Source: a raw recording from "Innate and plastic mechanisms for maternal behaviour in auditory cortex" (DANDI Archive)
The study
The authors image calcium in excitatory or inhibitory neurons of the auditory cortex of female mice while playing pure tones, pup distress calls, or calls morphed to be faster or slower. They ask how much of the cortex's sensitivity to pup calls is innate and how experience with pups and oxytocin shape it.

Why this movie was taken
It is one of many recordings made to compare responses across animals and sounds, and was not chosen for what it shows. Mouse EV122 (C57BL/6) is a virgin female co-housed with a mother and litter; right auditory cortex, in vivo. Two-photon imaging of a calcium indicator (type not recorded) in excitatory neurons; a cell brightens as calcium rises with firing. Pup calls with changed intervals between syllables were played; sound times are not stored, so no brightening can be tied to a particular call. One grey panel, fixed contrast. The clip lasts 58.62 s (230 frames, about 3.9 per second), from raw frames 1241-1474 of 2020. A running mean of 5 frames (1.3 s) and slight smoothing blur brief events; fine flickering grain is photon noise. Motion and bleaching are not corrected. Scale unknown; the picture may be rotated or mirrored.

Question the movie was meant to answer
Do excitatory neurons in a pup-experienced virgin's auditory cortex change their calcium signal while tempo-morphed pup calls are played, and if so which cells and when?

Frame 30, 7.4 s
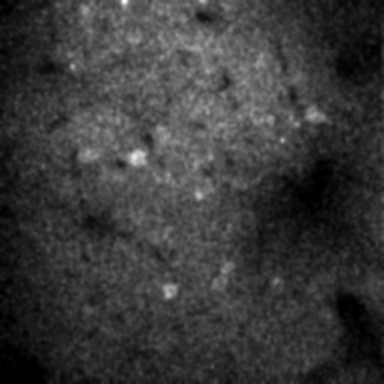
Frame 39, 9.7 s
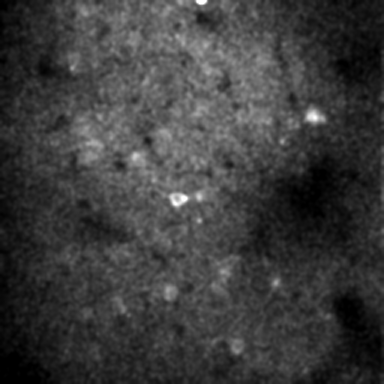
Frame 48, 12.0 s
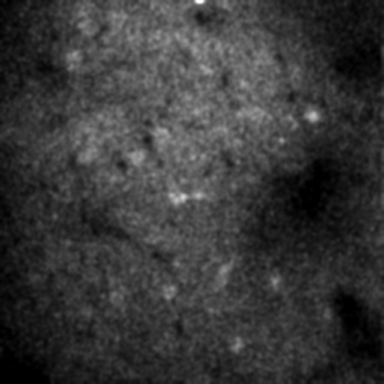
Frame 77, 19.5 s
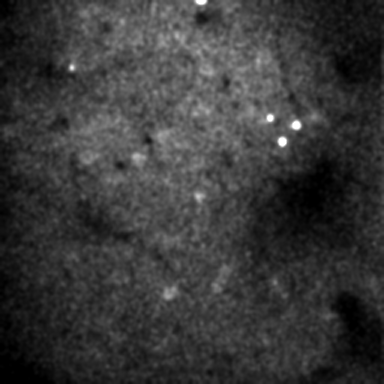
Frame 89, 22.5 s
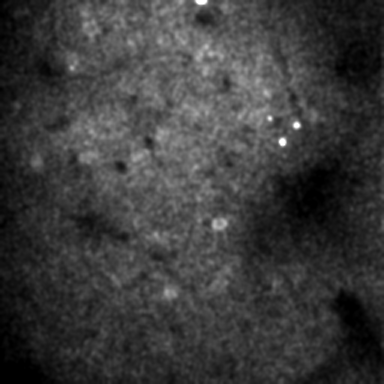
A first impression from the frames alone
Arbor flashes fall in moments when overlapping subsets of the same somata are active. Seen: when the arbor lights near 3.6 s, the soma left of the small vessel and the shadow-side soma are also up. Near 33-34 s both of these are up again, with the vessel's other soma, an upper-left ring and the lower cell. Near 56.8 s the arbor returns with the vessel's other soma, the upper-left ring, the lower cell and the field-edge soma. Inference: the arbor may belong to, or receive input from, a loose ensemble recruited repeatedly with partial membership. Some members, such as the upper-left ring at 11.5 and 23.3 s, also appear without the arbor, and the 41 s flash had few somatic partners, so chance or a recurring favourable plane is possible.

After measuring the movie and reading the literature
Real repeating dendrite flashes, no demonstrated cell ensemble
Five small spots in the mouse auditory cortex flash together four times in a minute, most simply because they are pieces of one nerve cell, but cell bodies are not lit more often at those four moments than at other moments.

The decisive tests could not be run: the full recording would supply more flashes, sound times would separate shared drive from coupling, and a z-stack would show whether the spots are one cell. In the minute available, the wider ensemble test came out against the claim.

The first reader saw a beaded arbor flash repeatedly, noticed that some of the same cell bodies were lit, and suggested a loosely recurring ensemble.

The arbor is real. Five of five spots brighten together at four of four flashes: frames 13-19, 132-137, 160-164 and 219-224. Their traces correlate at 0.60-0.75; the same five-point pattern placed elsewhere never exceeds 0.10. The running mean did not create this, since every fifth frame gives 0.66-0.71, and neither shift, brightness nor sharpness of nearby structure follows it. Outside the flashes the spots are uncorrelated (0.04), so the link rests on four events. One neuron cut several times by the plane is the natural reading but is inferred. Branches of one neuron are known to share transients, and a second, three-spot unit does so here and in another recording of this field (at least 0.90). No body follows all four flashes; the nearest is bright at one.

The partners are seen at two flashes. Near 33 s five of the six named cells are high, at 57 s two, at the other flashes none by the same threshold; the shadow-side soma, named at 3.6 s, is at its median. Across all bodies, 12 of 92 cell-events are active against 11 expected, and with automatic regions 21 of 268 against 26. Restricting to the reader's three flashes changes nothing (p 0.35 and 0.56).

Some measurements favour the reader. The six named cells are raised at those three flashes (7 of 18, against 1.9 expected, p 0.02), and the 33 s flash alone is raised in my hand-picked set (p 0.04), though not in the automatic one (p 0.37). But these six were chosen from these flashes, five of the seven come from one of them, their co-variation without the suggesting windows is weak (0.10, p 0.08), and it is absent in the second recording. The test recovers six injected partners of 23 in 85% of runs but usually misses two to four, so a very small group is not excluded.

The source paper could not be opened; the record mentions neither arbors nor ensembles. What remains is ordinary: probably one neuron's processes flashing together, with chance somatic company in a short excerpt.

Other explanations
1. Loose ensemble with partial membership including the arbor's parent (about 0.08). For: six named cells co-vary in this clip (mean r 0.26, null 95th percentile 0.12) and are raised at 7 of 18 cell-events vs 1.9 (p 0.02). Against: 5 of those 7 come from one flash; leaving out frames 110-145 and from 215 on gives r 0.10, p 0.08; absent in the second recording; 23 and 67 unselected regions null.
2. Common sound drive (about 0.15; can coexist with the best explanation). For: ROIs synchronise beyond chance (p 0.006). Against: no coincidence excess at arbor onsets and no significant common period in the main clip (p 0.32). Not decidable without sound times.
3. Focus or motion artefact (about 0.02). Against: shift r below 0.1 in size and of differing sign at the flashes; focus proxy r 0.11, ordinary at all four flashes.
4. Arbor of the nearby body at (196,36) (below 0.05). For: r 0.31 with spots B-E. Against: its z is -0.5, 7.1, 0.7, 0.0 at the flashes, and its large event in rec_15980493 (z 14.6) gives only 0.5-4.4 in spots B-E.
5. Several cells sharing input rather than one neuron: not excluded; no tracing.

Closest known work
Nearest: PMC6974354 (opened): sibling tuft branches of single layer 5 neurons in awake mouse visual cortex share nearly all calcium transients (r 0.92). Same: separate pieces flashing together. Differs: sparse labelling and reconstruction; here auditory cortex, dense labelling, no tracing, r 0.60-0.75.
PMC9233502 (opened): layer 2/3 tuft dendrites in mouse auditory cortex; branches of one neuron typically similar (event correlation about 0.7). Same area and phenomenon; anaesthetised, fear learning, traced to the soma.
PMC12121936 (opened): groups axon or dendrite regions as one cell by high correlation.
PMC8376248 (opened): ensembles tested against circular-shift surrogates, visual cortex.
PMC12685297 (opened): different subsets of co-tuned auditory cortex cells on each repeat of a sound; resembles 'partial membership', with known sounds.
PMC6664352 (abstract only): review of calcium signals by compartment.
Left as new: nothing demonstrated.

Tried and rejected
Ensemble by level, by onset, per flash, with hand-picked and automatic regions: null except the selected six and the 33 s flash in the hand set. Motion, brightness, focus proxy, temporal averaging: rejected. Common period in the main clip: not significant (p 0.32); apparent periods in the other two clips are dominated by one or two population events and the null does not preserve synchrony, so they are not used. Parent at (196,36): not supported. Whole-field map for another parent: none. Large correlation groups in a check with mean r below 0.6 are chained and not interpreted. Could not run: full 2020-frame recording (only this 230-frame excerpt is available), sound-triggered averages, tracing.

